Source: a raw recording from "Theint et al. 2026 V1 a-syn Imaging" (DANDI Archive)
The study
Lewy body dementias involve alpha-synuclein aggregates in cortical neurons and impaired visual perception. The authors inject primary visual cortex (V1) of Thy1-jRGECO1a mice with alpha-synuclein pre-formed fibrils, which seed aggregates, or a control solution, and image the awake mice through a cranial window over the following months.

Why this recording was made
It is one of many, covering spontaneous and visually evoked activity, and was not chosen for what it shows. Mouse 904, awake and head-fixed before a black screen, 1 month after injection; the file does not say which injection. Two-photon imaging of upper-layer V1; the red calcium indicator jRGECO1a brightens when neurons fire and does not report aggregates. Left: fluorescence. Right: rise above each pixel's 30th percentile in the clip, 0% (black) to +84% (white), smoothed; faint flickering grain is photon noise. Pixels 1.1 µm; 150 frames, 0 to 59.6 s, each averaging 4 raw frames taken at 10 Hz, so brief events are blurred. This is a one-minute excerpt of 3000 raw frames. Frames were rigidly aligned; motion in depth and bleaching are uncorrected. No stimulus events are listed.

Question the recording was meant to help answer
How does cortical alpha-synuclein pathology affect spontaneous neuronal activity in V1?

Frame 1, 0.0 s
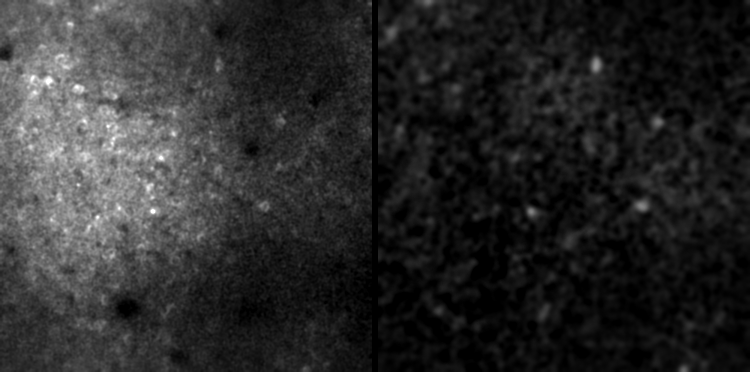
Upper-layer V1 has a few scattered neurons active over a mild, field-wide rise in background, while most somata sit near baseline. In Thy1-jRGECO1a lines, expression is mainly in excitatory pyramidal neurons (PMC6181368). Spikes open voltage-gated calcium channels, calcium binds the indicator, and fluorescence jumps and then decays as calcium is pumped out, with a half-decay of about 0.1 to 0.2 s in V1 neurons of these lines (PMC6181368).

The raw image shows small bright cell bodies, some of them rings because the indicator is largely kept out of the nucleus, set in a haze of neuropil made of dendrites and axons. Some steady bright dots may be indicator accumulated in lysosomes, which these lines show. The round dark gaps are probably blood vessels, which carry no indicator. The dim side of the field could reflect weaker expression or light blocked by overlying vessels, so low brightness there does not mean silent cells.

In the activity map, about four soma-sized spots stand out, well separated and including some in the dim region, above a faint haze a few percent over its usual level. That fits sparse spontaneous firing, as is usual in upper-layer cortex, where recurrent excitation is held in check by inhibitory interneurons. Alpha-synuclein aggregates could disturb this balance by altering synapses or excitability. Whether this mouse carries them is unknown, and one frame cannot show a firing rate.

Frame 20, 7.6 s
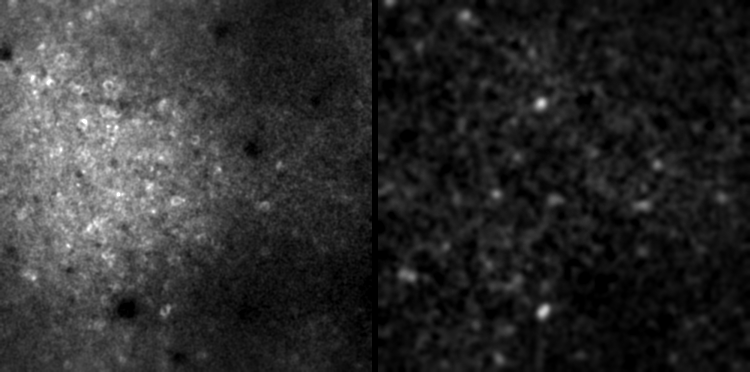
The network stays sparse and then recruits its broadest group so far, a loose assembly that turns over within about a second. A pooled neuropil rise at 2.0 to 2.4 s, with only weak somatic signals, collapses by 2.8 s, and the background stays low until 6.0 s while one or a few cells fire strongly, as at 4.0 and 5.2 s. At 6.4 s the background jumps and three somata brighten sharply. By 6.8 to 7.2 s about 15 somata are up, mostly in the well-labelled region, and by 7.6 s the group is breaking up.

Its members keep different time. The strongest at 6.4 s fades in steps to baseline by 7.6 s, while another dips at 6.8 s and is stronger again at 7.2 s, which means renewed firing. Bright somata probably reflect short bursts of spikes, since calcium from closely spaced spikes adds up.

The group could share recurrent excitation or a common input, perhaps tied to arousal, because the neuropil, which pools axons and dendrites, rises with it. Small depth motion could add to that rise. Some neurons repeat: one in the dim region is active at 0, 5.2 and again at 7.6 s, so active cells are not drawn evenly from the population. Nothing here separates seeded from control cortex.

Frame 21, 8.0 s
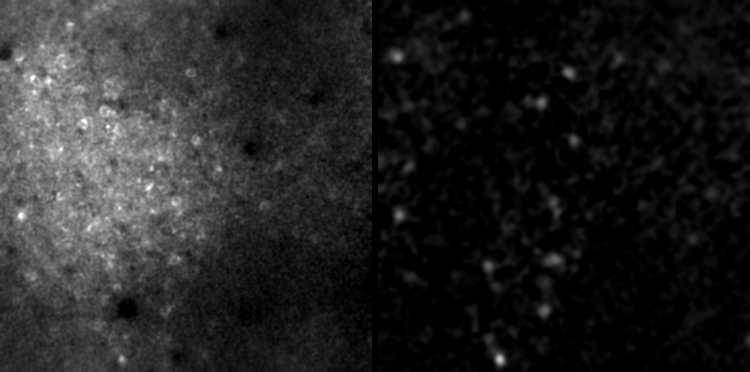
Activity passes to a largely new set of neurons within one 0.4 s frame, while the network stays sparse. The two strongest somata at 7.6 s are still visible but clearly dimmer, as expected if they stopped firing or slowed and their calcium is being cleared over some hundreds of milliseconds. Three somata in the dim region have dropped to near baseline.

Several others have risen, including two near the fading upper cell. The strongest now was already weakly active at 7.6 s, so it probably kept firing or fired more, adding calcium to what remained. This staggered timing argues against one fully synchronous burst.

The background also falls across the field, repeating the earlier dip. Neuropil reflects pooled activity in dendrites and axons, so shared input may have dropped, perhaps with arousal, even as individual cells fired. A small depth shift could also dim the background and swap some somata in and out of focus, so not every change is certain to be spiking.

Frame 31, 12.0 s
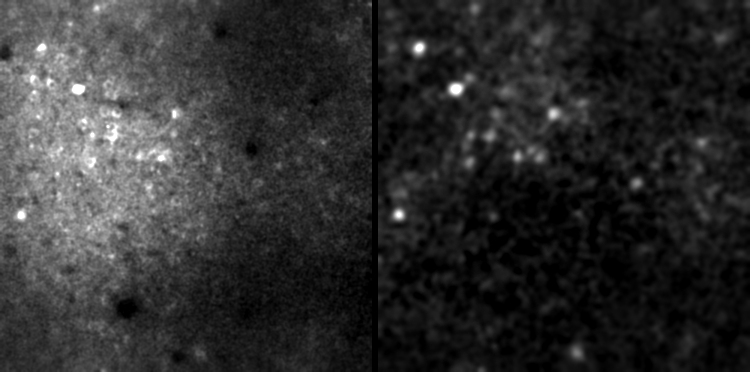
After about three quiet seconds, the network appears to recruit a local group of neurons. From 8.8 to 10.8 s only a few somata are active at a time, and the 8.8 s pair drops to one cell by 9.2 s. The background dips again at 9.2 and 10.8 s. By 11.2 s it has recovered and a few cells are weakly active. Within the next 0.8 s three somata brighten strongly and about eight weaker ones appear, mostly clustered in one part of the well-labelled region with hazy neuropil between them, while much of the field stays near baseline.

This clustering fits shared input or local recurrent excitation, probably with bursts in the strongest cells. One of them was also active at 8.0 s and faintly at 11.2 s, so it is a repeat participant. However, some ringed somata seen at 8.0 s are now indistinct, so a depth shift, perhaps from movement, may have brought some cells into focus. One such event cannot indicate pathological hyperactivity.

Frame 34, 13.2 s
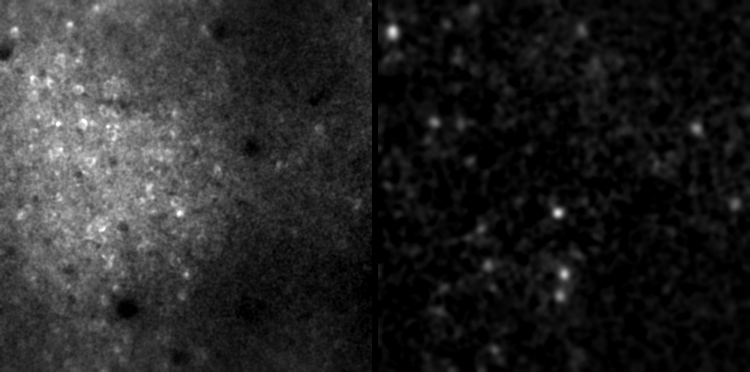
The local group winds down over about a second while a smaller, scattered set of neurons takes over. The hazy neuropil signal around the group has largely gone by 12.4 s, as expected if shared or recurrent input was brief. Two of the three strongest somata fade in place, still faint at 12.8 s and near baseline by 13.2 s. One of them roughly halves with each 0.4 s frame, slower than the 0.1 to 0.2 s half-decay reported for this indicator in V1 neurons (PMC6181368), so its firing probably tapered off rather than stopping at once. The uppermost drops almost completely within 0.4 s, as a burst that simply ends should.

New activity builds unevenly. One cell near the field's edge is already active at 12.4 s and is strongest at 13.2 s. Another is faint at 12.8 s, then brightens, joined by two neighbours, all in a part of the labelled region that was near baseline at 12.0 s. Ringed somata also look sharper again, so a small depth shift could contribute. The event ended promptly, without spreading, but that alone cannot show whether inhibition is intact.

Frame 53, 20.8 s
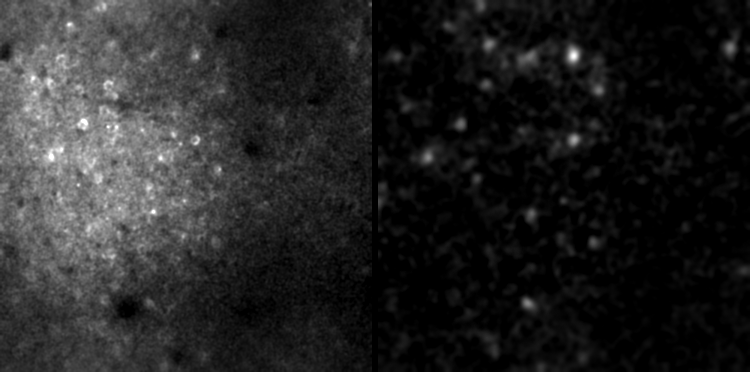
The network keeps turning over small sets of active neurons, with one strong relay between two cells and a broader but still sparse group at the end. The 13.2 s cells have mostly faded by 14.4 s, and only a few somata stand out at 15.6 s. Near 17.6 s about ten somata rise. One that also fired at 6.4 and 7.2 s peaks at 18.0 s and falls, while another, near baseline at 16.8 s, climbs to its peak at 18.4 s. This second cell holds half its signal through 19.2 s before dropping, too long for one burst to clear, so it probably kept firing for about a second.

A ringed neuron, modestly active at 16.8 s, brightens from 19.2 s to a strong peak at 20.0 s and is still up at 20.8 s, another repeat participant. By 20.8 s about ten somata are active, most in one half of the field. Shared input could explain this, but different ringed somata look sharp, so a small depth shift may have revealed some.

The background rises at 14.4 and 16.8 s and falls at 15.6 and 19.6 s, following the number of active somata only loosely. It therefore probably includes distributed input as well as local firing.

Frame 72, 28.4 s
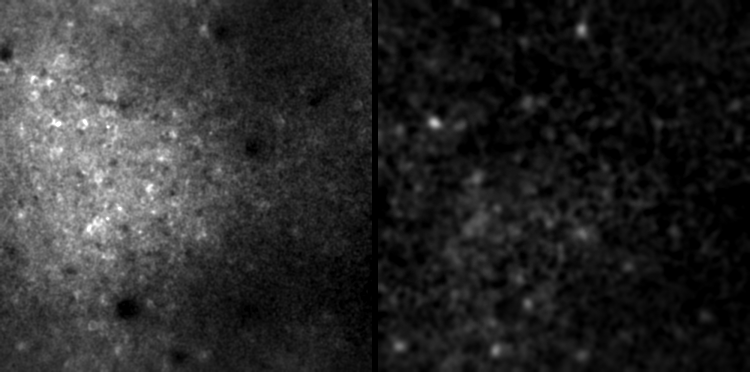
The network falls quiet after the broad group, then recruits two small groups in turn, each accompanied or followed by a pooled neuropil rise. By 22.0 s most of the earlier somata are near baseline. At 24.0 s haze spreads over the labelled region with several weak somata, and over the next 0.8 s three neurons along the dim side brighten strongly. They peak together near 24.8 s but separate afterwards: two have mostly faded by 25.6 s while the third stays bright until then, probably by continued spiking, and all are low by 26.0 s. Strong signals there confirm that dim labelling does not mean silent cells.

A cell in the labelled region is weakly active at 26.0 s, peaks at 27.2 s beside weaker neighbours, and is gone by 28.4 s. A ringed soma active at 20.8 s returns at 27.2 s and fades as a close neighbour takes over, another repeat participant.

At 28.4 s a hazy patch spreads through part of the labelled region with few strong somata. Incoming axons or dendrites of out-of-plane cells could carry this activity. Structure in the field looks as sharp as usual, so depth motion is a less likely cause.

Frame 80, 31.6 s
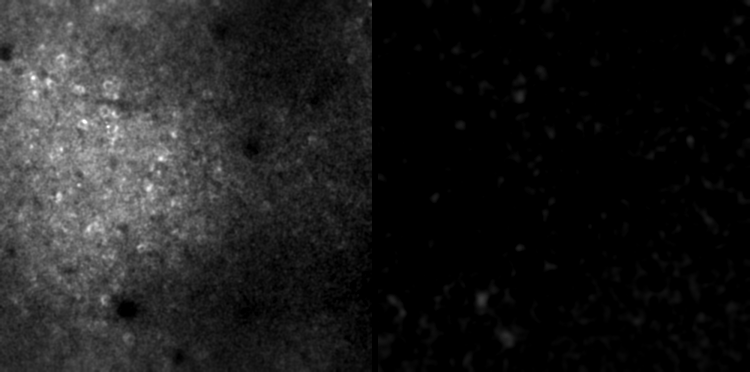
The network returns to sparse, rapidly changing activity and then runs down over about a second to the quietest moment of this interval. The neuropil rise at 28.4 s has largely gone by 28.8 s, so its input was brief. A weaker haze at 29.6 s lies in a different part of the field.

Two neighbouring somata show distinct timing: the one dominant at 28.4 s fades steadily while the ringed cell beside it, weakly active at 28.8 s, peaks at 29.6 s. That ringed neuron is near baseline at 30.4 s and strong again at 31.2 s. Repeated firing, with calcium cleared between bursts, fits better than a single long decay. Elsewhere, two widely separated somata rise at 30.4 s, one in the dim region, and both have faded by 31.2 s.

The background declines stepwise from 30.4 s, and by 31.6 s almost every soma is low with it. Ringed somata and vessels stay sharp through the decline, so waning shared drive explains it better than a depth shift, although fluorescence cannot prove that every cell is silent.

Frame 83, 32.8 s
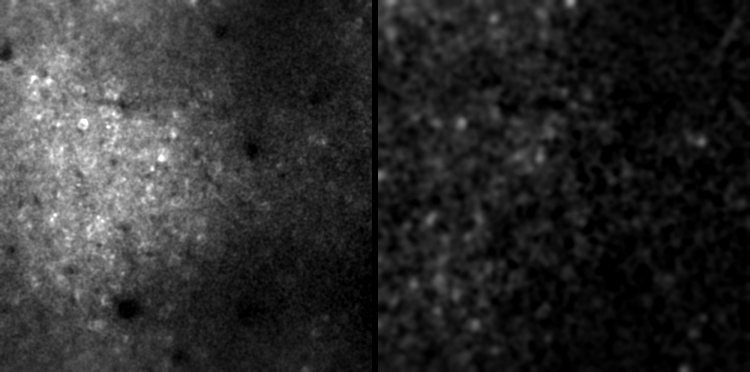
The network resumes sparse firing within 0.4 s of the quiet moment, and a pooled neuropil rise follows. At 32.0 s two neighbouring somata brighten strongly from near baseline, with a weaker third nearby and one cell in the dim region. The pair then separates in time: the upper neuron stays bright at 32.4 s and has faded by 32.8 s, while the lower one is faint at 32.4 s and partly recovers at 32.8 s. Their different courses suggest a shared onset followed by independent firing, probably with a second, smaller burst in the lower cell.

By 32.8 s a ringed soma has brightened and haze covers much of the labelled half, with only modest somatic signals. Distributed synaptic input or activity in passing axons could produce this pattern, perhaps through arousal. Bright haze lowers the contrast of some rings, but the field's fine structure is otherwise unchanged, so a large depth shift is unlikely. The rapid return shows that the 31.6 s low was not the start of lasting silence.

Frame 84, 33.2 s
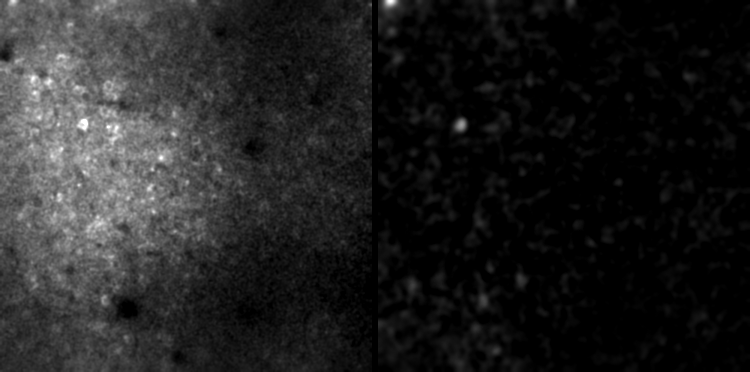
The network drops back to very sparse activity within 0.4 s, while one neuron keeps firing, or fires more, as its surroundings go quiet. The pooled neuropil rise collapses across the labelled half, and the modest somatic signals within it fall to near baseline. Fixed structure stays sharp, so the shared input probably ended.

The ringed soma that was rising at 32.8 s brightens further against this falling background, so the neuropil haze cannot account for its signal. Continued spiking probably added calcium faster than it was cleared. Its dark nuclear centre looks filled in, as it may when the surrounding cytoplasm is very bright; a small shift in focus could add to this but need not.

A second, soma-sized signal, weak at 32.8 s, brightens strongly at the corner of the field, probably another active neuron, though brain motion could have brought it into view. The brief haze again shows that pooled activity and individual firing can diverge.

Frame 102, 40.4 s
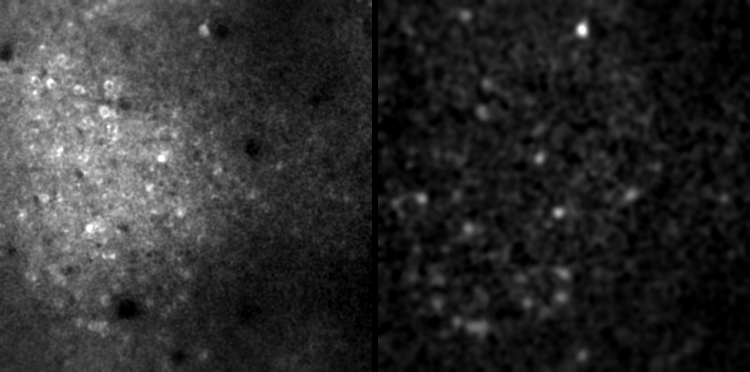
The network keeps rotating through small sets of neurons while one repeat participant fires in at least four separate bursts. The ringed soma that was bright at 33.2 s is at baseline by 33.6 s, then peaks at 34.4, 36.8 and 37.6 s, with a smaller rise at 38.4 s and nothing by 39.2 s. It reaches baseline again at 35.2 to 35.6 s, so its calcium is cleared between bursts, and these are repeats rather than one sustained discharge. A different neuron ramps from 34.8 s, dominates at 35.6 s, has largely faded by 36.8 s and is modestly active again at 40.4 s.

From 36.4 to 37.6 s about ten somata are active at a time, in the labelled region and beyond, without a large background rise. Only a few stand out at 39.2 s. By 40.4 s a neuron beside a probable vessel, already rising at 40.0 s, brightens strongly with about a dozen weaker cells and a diffuse background rise. Shared drive could cause this, although newly sharp rings mean focus may also have changed.

The background was higher at 35.6 s with one dominant cell than at 36.8 s with several, so it follows somatic firing only loosely.

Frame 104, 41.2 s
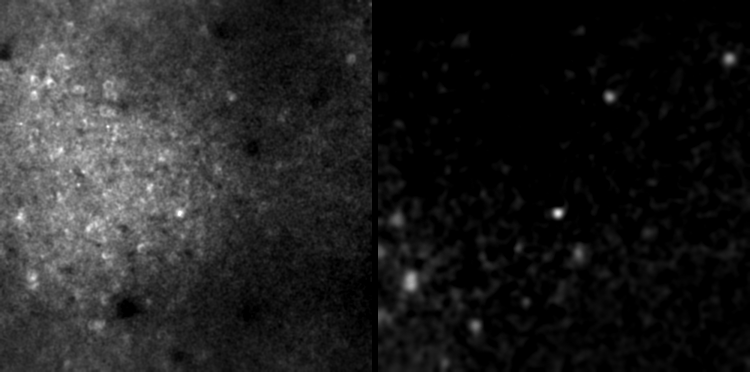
The network narrows from scattered weak activity to about five clear somata, while one neuron sustains its firing. The cell beside the probable vessel is already faint by 40.8 s and almost gone by 41.2 s, as expected when a short burst ends and calcium is cleared. A neuron in the labelled region, modestly active at 40.4 s, becomes the strongest at 40.8 s and stays bright at 41.2 s. Continued spiking probably renewed its calcium.

By 41.2 s two separate neurons in the dim region have risen from near baseline, and a soma near the opposite edge, faint at 40.8 s, has strengthened. They stand out against a falling background, so a general neuropil rise cannot explain them.

That fall is uneven, deepest across the upper half of the field. Several ringed somata there remain distinct, so regional loss of synaptic drive is the simpler explanation. A small tilt is not excluded, and the vanished weak cells need not all have fallen silent.

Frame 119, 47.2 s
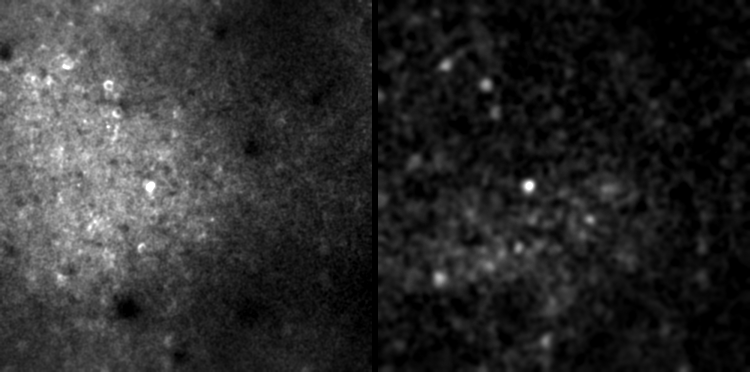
The network passes through a stretch without strong bursts, dips to a field-wide low, then recruits one neuron strongly together with a pooled neuropil rise. All five somata prominent at 41.2 s have fallen near baseline by 42.4 s, consistent with firing ending and calcium being cleared. At 42.8 s haze spreads across the field almost as high as at the interval's end, with only weak somata. At 44.4 s the balance differs: about a dozen modest somata are up, mostly in the labelled region, while the haze is weaker. One neuron at the field's edge is active from 44.4 to 45.2 s and gone by 45.6 s.

At 46.0 s the background falls to its lowest level so far, about 10% under its usual value, with almost no active somata. Ringed somata keep their usual sharpness, so loss of shared synaptic drive fits better than a depth shift.

The neuron that dominates at 47.2 s was weakly active at 45.2 to 45.6 s and silent at 46.0 to 46.4 s, so this is probably a fresh, larger burst. Several weaker somata and a lower-field haze accompany it, which could reflect shared drive. Some rings change in sharpness, so motion may exaggerate this last rebound.

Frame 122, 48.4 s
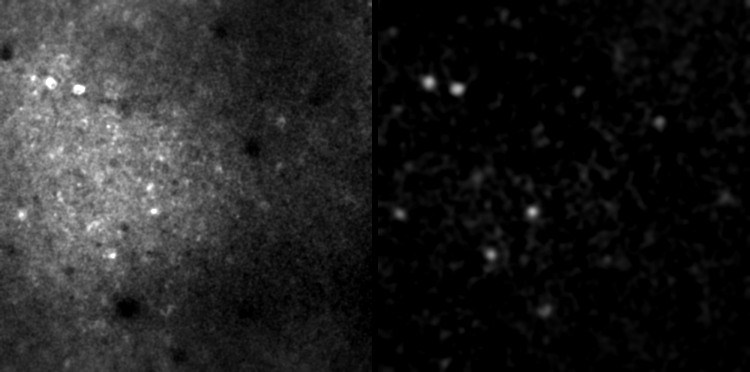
The network hands activity from one dominant neuron to a new, scattered set within about a second, while its pooled neuropil signal falls away. The neuron that led at 47.2 s dims in steps, moderate at 47.6 s, faint at 48.0 s and near baseline by 48.4 s. It roughly halves every 0.4 s, slower than the 0.1 to 0.2 s half-decay reported for this indicator in V1 (PMC6181368), so it probably fired a dwindling tail of spikes as calcium was cleared. A close neighbour rises at 47.6 s and is gone by 48.0 s, a short burst by contrast.

The new set joins in sequence. A neuron in the dim region is up from 47.6 through 48.4 s, probably through continued spiking. One in the upper labelled region brightens strongly at 48.0 s, and an adjacent soma follows at 48.4 s as the first weakens. Local excitation could link them, but one staggered pair cannot show it.

By 48.4 s about six somata stand out against the lowest background of this interval, so haze cannot explain them. Reduced shared drive probably lowered the neuropil; fine structure is close to its usual sharpness, so a depth shift is a weaker explanation.

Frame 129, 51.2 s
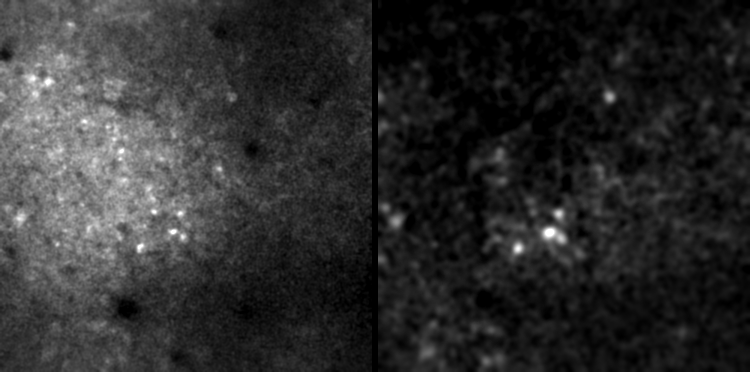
The network falls to one of its deepest lows, then builds a compact local group over about a second. At 48.8 s the background drops about 8% below its usual level across the field while structure stays sharp, which fits a loss of shared synaptic drive. The upper pair that led at 48.4 s is faint by then and near baseline by 49.2 s. A neuron to one side rises at 48.8 s and fades over the next 0.8 s, so single cells still fire during the low.

The new group assembles in steps. One soma brightens sharply at 50.0 s and stays up through 51.2 s, probably through renewed spiking. A close neighbour joins modestly at 50.8 s, and by 51.2 s an adjacent cell dominates, with another bright nearby. Shared input or local excitation could recruit them this way, though one sequence cannot show a connection. In the dim region, a neuron bright at 50.4 s is gone by 51.2 s as another rises.

Haze also jumps across much of the field at 51.2 s. It may be pooled synaptic activity, but rings and a vessel-like streak have softened, so a depth shift may contribute.

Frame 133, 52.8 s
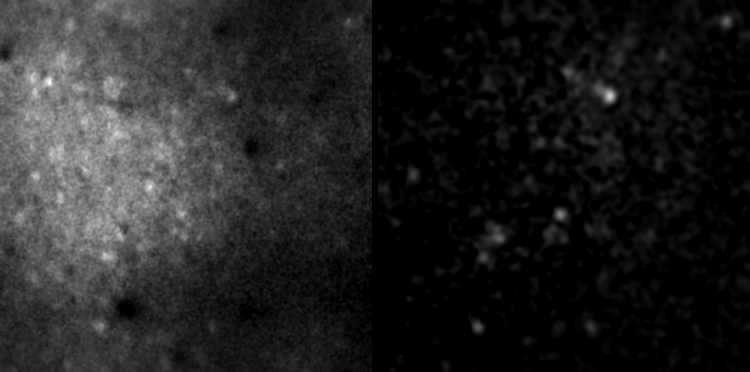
The local group grows into the largest event so far, peaking at 51.6 s and winding down over about a second. At 51.6 s more than twenty somata are up, against about six in a typical frame, and the background is at its highest, nearly 13% over its usual level. Another soma joins the local group, and cells far outside it rise too, including one beside a probable vessel that jumps from near baseline. Such widespread recruitment together with a field-wide neuropil rise favours shared input over purely local excitation, although some cells could fire by chance.

The cells then follow different courses. The vessel-side neuron fades in steps through 52.8 s, more slowly than this indicator alone would, so a few further spikes probably stretched its decline. One at the labelled edge peaks later, at 52.0 s. The group's dominant neuron stays bright through 52.0 s, probably by continued spiking, and by 52.4 s is no stronger than its immediate neighbours.

The background falls from 52.0 s, which fits waning synaptic drive. At 52.8 s, however, somata and rings blur more than in any earlier frame, a clear sign of brain movement. One dim-region neuron still stands out, but the disappearance of the others at that moment cannot be read as silence.

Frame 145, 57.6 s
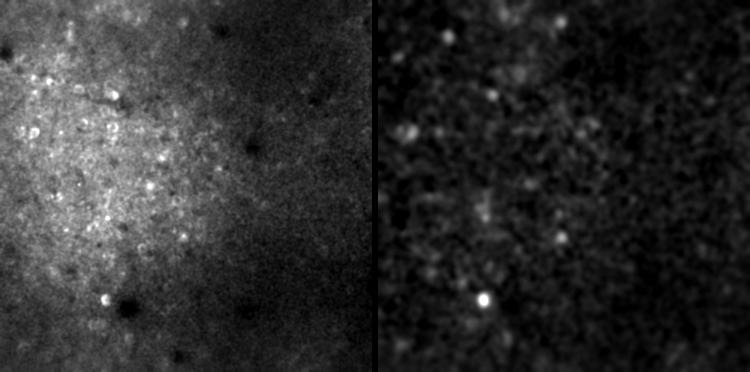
The network keeps passing activity among small sets of neurons, with each cell on its own time course, and builds two broader groups either side of a brief low. The field is still blurred at 53.2 s and recovers by 53.6 s, when the dim-region neuron that lasted through the previous event is near baseline and several somata in the labelled region are up. The strongest peaks at 54.0 s and fades by 54.4 s, while a modest member brightens, probably by increased spiking.

A neuron near the upper edge is strong from 54.4 to 55.2 s, weakens, then rises again at 56.8 s, so it fires repeatedly. Another is bright only around 55.2 s. By 55.6 s about ten somata are up with a background rise; by 56.4 s both have collapsed. A larger group of ten to fifteen follows at 57.2 s, when a soma beside a probable vessel, modest at 56.8 s, is strongest, and that cell still leads at 57.6 s. One dim-region cell is active at 56.0 and 56.8 s.

Ringed somata are sharp both when the background is low, at 54.4 s, and when it is high, at 57.6 s. Visible sharpness therefore does not predict its level, leaving room for changing synaptic drive, though smaller depth shifts remain possible.

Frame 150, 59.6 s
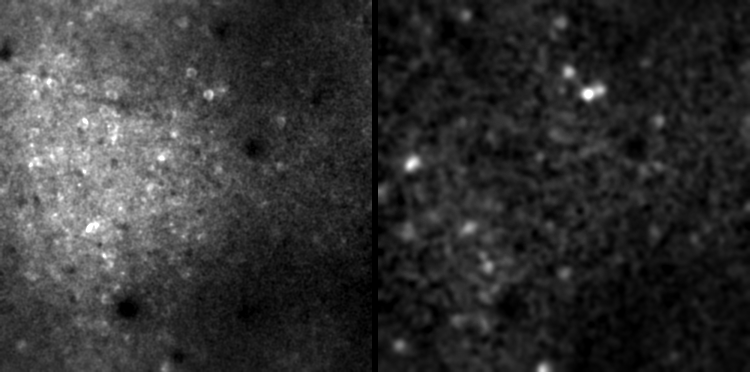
The network passes brief bursts among a few neurons and then climbs into a broad rise that is still growing when the clip ends. The vessel-side neuron that led at 57.6 s is weaker at 58.0 s and gone by 58.4 s, while another in the upper labelled region jumps to a strong peak at 58.0 s and is itself faint by 58.4 s. These rapid falls fit short bursts followed by calcium clearance. A neuron near the labelled edge instead climbs from 58.4 s and stays strong at 59.2 and 59.6 s, probably through continued spiking.

After a dip at 58.4 s, with rings still sharp, the background rises in every frame. By 59.6 s it is about 10% over its usual level across both the labelled and dim regions, and a dozen or so somata are active. Three neighbouring somata bordering the dim region, weak at 59.2 s, become the most conspicuous group. Shared input reaching much of the field is the simplest explanation; local excitation could add to the cluster.

The clip stops before this event peaks or ends, so its size and duration are unknown. One minute from one mouse with unknown injection cannot show whether pathology alters this activity.

